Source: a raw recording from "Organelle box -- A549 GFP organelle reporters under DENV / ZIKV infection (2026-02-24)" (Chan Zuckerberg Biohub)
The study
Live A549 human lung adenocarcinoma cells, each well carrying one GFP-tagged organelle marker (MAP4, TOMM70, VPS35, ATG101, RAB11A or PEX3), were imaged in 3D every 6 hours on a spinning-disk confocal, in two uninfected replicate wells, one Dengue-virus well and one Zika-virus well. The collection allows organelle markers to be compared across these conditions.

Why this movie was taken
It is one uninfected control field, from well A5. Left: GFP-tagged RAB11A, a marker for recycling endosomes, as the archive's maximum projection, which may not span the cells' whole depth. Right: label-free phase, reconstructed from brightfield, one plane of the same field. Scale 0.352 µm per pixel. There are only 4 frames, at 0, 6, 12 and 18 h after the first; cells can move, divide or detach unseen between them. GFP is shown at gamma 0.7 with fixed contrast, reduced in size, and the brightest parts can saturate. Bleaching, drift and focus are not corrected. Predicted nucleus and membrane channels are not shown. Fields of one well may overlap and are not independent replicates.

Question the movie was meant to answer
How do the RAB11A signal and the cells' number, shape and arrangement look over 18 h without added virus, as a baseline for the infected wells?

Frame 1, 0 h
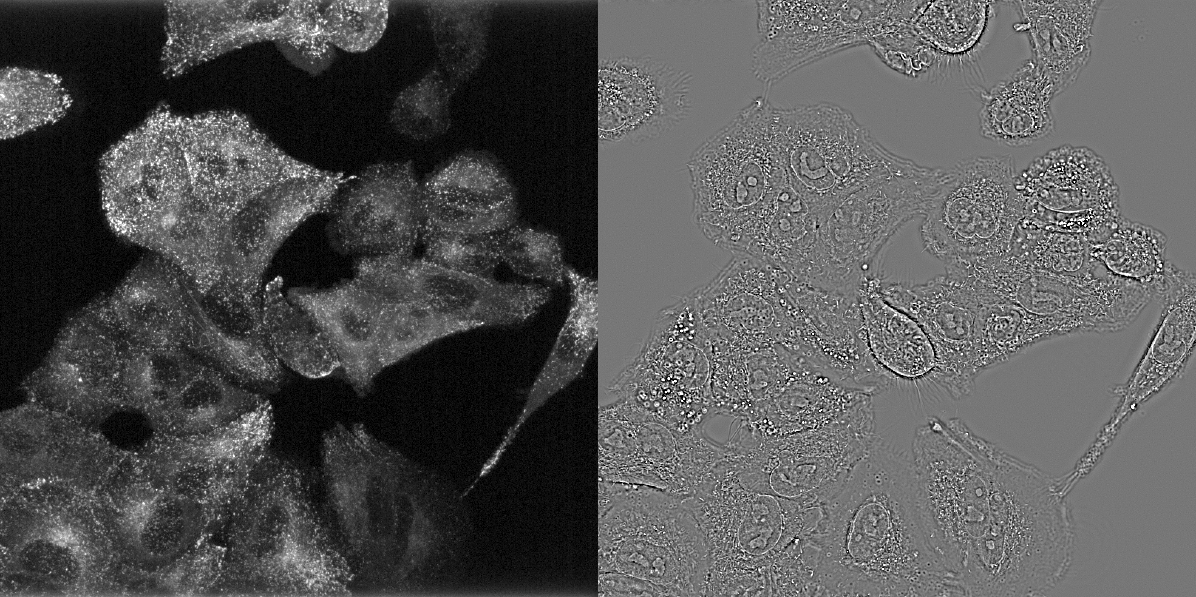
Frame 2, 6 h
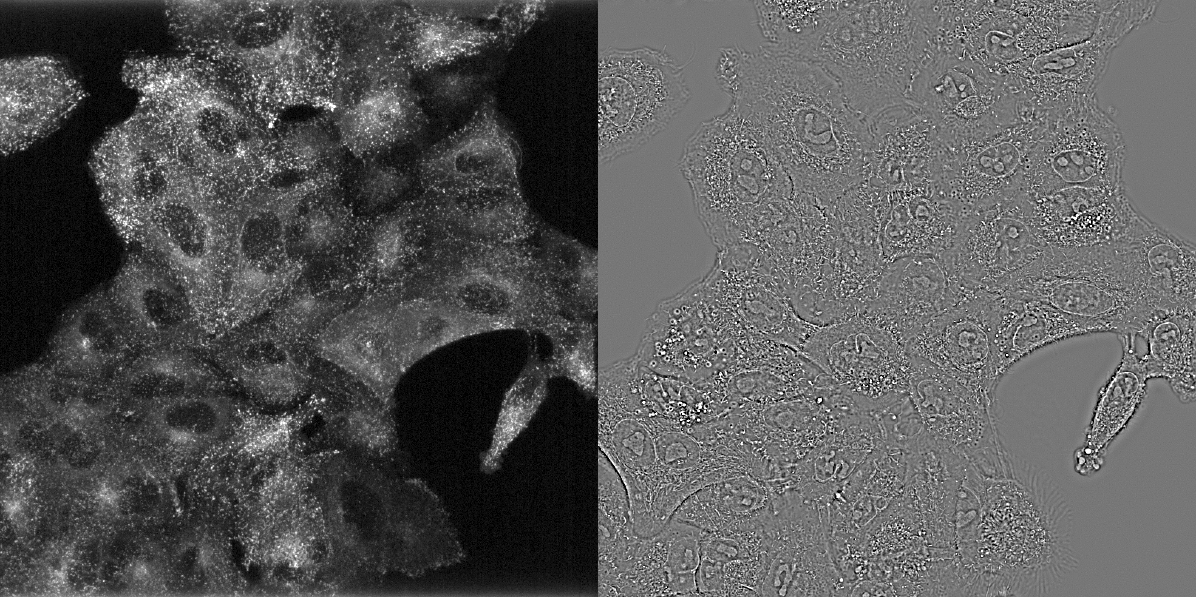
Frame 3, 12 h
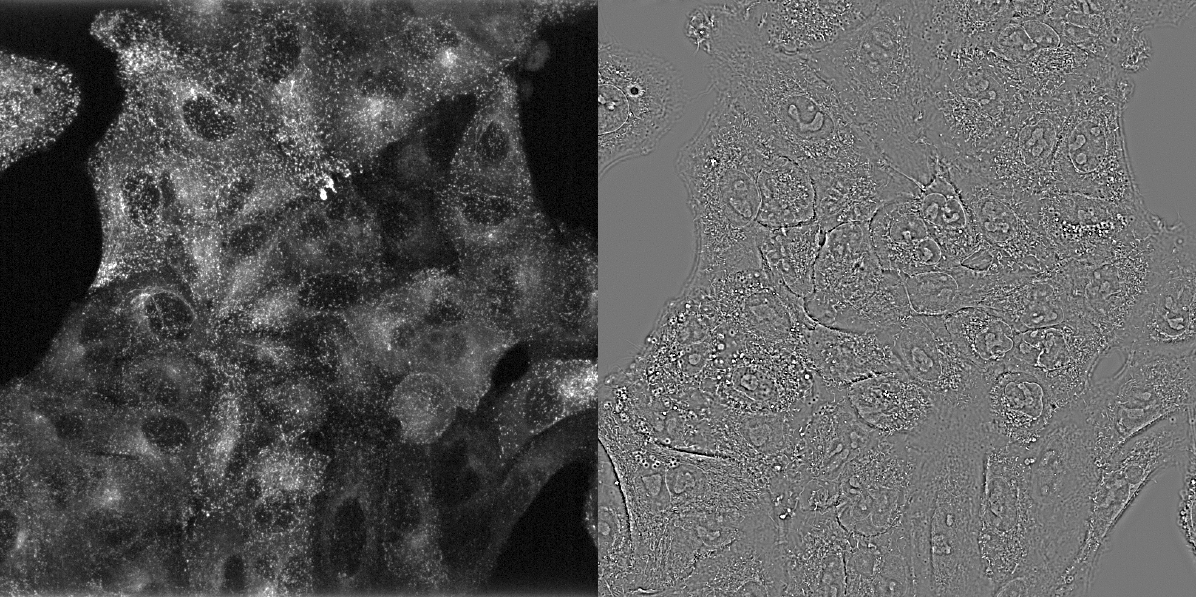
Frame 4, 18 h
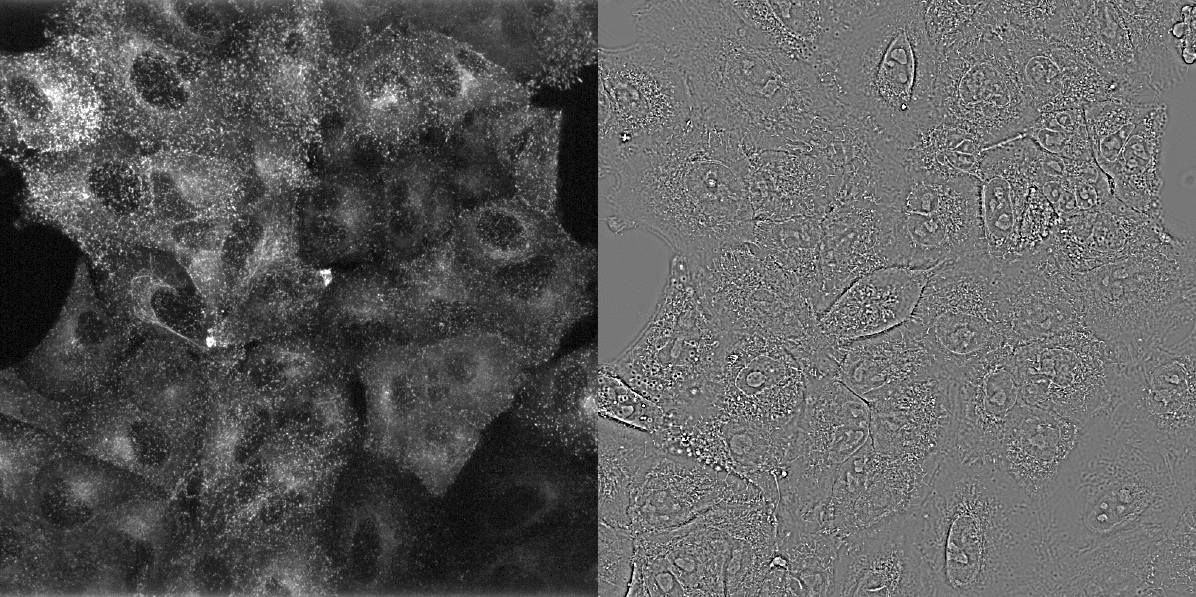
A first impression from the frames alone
One cell carries a filament-like GFP array around its nucleus; it may be tubular RAB11A endosomes, or a stray cell carrying a different marker. Seen: at 12 h several fine threads arch around one nucleus from a bright patch, and one appears to cross over the nucleus. At 18 h, in apparently the same cell, more threads sweep along one side of the nucleus and taper together. Its surrounding cytoplasm looks smoother and poorer in puncta than its neighbours'. No other cell in view at these times has a comparable array, although fainter curved threads were present in a cell below the bright island at 0 h. Inference: RAB11A tubules or carriers aligned on a microtubule bundle could produce this, as could local overexpression driving tubulation. The background lists a MAP4-GFP line in the same study, and MAP4 decorates microtubules, so a carried-over MAP4 cell is an explanation the notes did not consider. It matters for a control, because a rare cell of the wrong marker or a rare tubulating state could be misread in the infected wells.

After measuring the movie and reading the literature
Thread-like RAB11A cage around one uninfected cell's nucleus
In one uninfected lung-cancer cell, a green-tagged recycling-compartment marker that normally shows as dots also forms fine threads curving around the nucleus at 12 and 18 h; what the threads are was not tested.

What the threads are could not be tested: there is no microtubule or filament stain, z-stack, fast movie or MAP4 field. What follows on cause is inference.

RAB11A marks recycling endosomes, which in these A549 cells are mostly scattered dots with a haze by the nucleus. One cell position in this uninfected field differs. At 12 h fine threads arch over the nucleus and one crosses it; at 18 h a fan of threads wraps one side and gathers into a tail.

The threads are real image features. Four of five traced paths are brighter against their flanks than the 95th percentile of control paths, and smoother (variation 0.23-0.32 against about 0.4); the inner 18 h arch is not brighter. In a line screen of 10,191 overlapping windows the array ranks first and fourth, although windows without such arrays also rank high. Puncta are as dense there as nearby, which corrects the first reader.

Timing is less secure. At the matching place at 6 h no array is visible, and copies of the 12 h threads added to that image are plain to the eye. But the line score responds weakly to added threads, the 6 h image is about 12% less sharp, and automatic tracking failed. At 0 h a nearby cell carries fainter threads, scoring top of its frame; it could be the same cell after moving. So onset between 6 and 12 h is suggested, not shown.

A stray MAP4 cell remains possible but disfavoured (about 9%): MAP4 should label a network to the cell edge, and ordinary dots share the window, though the projection might add a neighbour's dots.

Across the data: 1 cell position in 2 of 4 frames here, 0 of 5 other movies with an equal. Weaker candidates chosen by eye occur in this field and in three other movies, perhaps of mixed cause.

The projection could superimpose threads and nucleus from different depths or cells, so 'around' and 'over' the nucleus are projected positions. It would not by itself create long smooth threads in two frames, but could flatten a membrane fold into a line.

The best explanation is RAB11A-bearing tubules or packed carriers along a perinuclear bundle (about 55%). Rab11A moves mainly on microtubules in A549. KIF13A overexpression gives Rab11A-positive tubules in HeLa. The nearest paper, PMC10695400, shows microtubule-bound Rab11a tubular networks in A549 after ATG9A loss plus influenza, and none in mock-infected cells. What is left as new is one unperturbed, perinuclear case. An intermediate-filament cage or membrane folds cannot be excluded.

Its use is a caution: a thread-bearing cell can occur without added virus, so a lone one in an infected well is not evidence of infection.

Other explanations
1. RAB11A-GFP, or its unbound fusion, coating an intermediate-filament (keratin/vimentin) cage: about 18%. For: smooth, curved, perinuclear, tapering. Against: no such Rab11 coating found in searches. Not separable here.
2. Membrane folds, overlapped cell borders or retraction fibres: about 14%. For: tail ends at a bright speck near a junction; projection superimposes layers. Against: phase along the threads is unremarkable (15th-65th percentile of shifted paths), but phase is one plane, so this is weak.
3. Stray MAP4-GFP or mixed-label cell: about 9%. For: fibres; cell identity before 12 h is not secured, and a thread-bearing cell lay within about 20 µm at 0 h and may be the same cell. Against: puncta of ordinary density in the window (though projection could add a neighbour's); MAP4 should give a network reaching the cell edge (established knowledge), whereas these threads stay near the nucleus.
4. Noise or compression: about 2%. Against: two frames 6 h apart, above controls.
Remaining about 2%: other.

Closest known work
Nearest, opened: PMC10695400 (passages): A549, GFP-Rab11a; ATG9A depletion plus influenza infection gives a microtubule-associated tubular network; no tubulation in mock-infected cells. Left as new: one perinuclear thread array with neither knockdown nor added virus.
PMC6946661 (opened, passages): live A549 GFP-Rab11A puncta move mainly on microtubules; no long stable threads in passages read.
PMC9081326 (review, opened, passages): KIF13A overexpression in HeLa gives long Rab11A-positive tubules from perinuclear region to cortex; differs by overexpression, cell type and layout.
PMC9203059 (opened, passages): endogenous mNeonGreen-Rab11a is in perinuclear vesicles; overexpression gives large vesicles; no threads in passages read.
PMC11647624, PMC10505911 (not opened, search openings only): perinuclear vimentin, relevant to rival 1.

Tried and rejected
Two line detectors were swamped by puncta and cell edges; an earlier version returned nothing. Tracking by phase correlation failed (incoherent shifts), so identity rests on nucleus position by eye. The line score as proof of absence at 6 h was rejected after injection. A puncta-poor cell was rejected. Phase border along threads: none found, one plane only. My first draft's claim that the array arose within 6 h in the same cell, and that this makes a MAP4 cell about 4% likely, was narrowed.

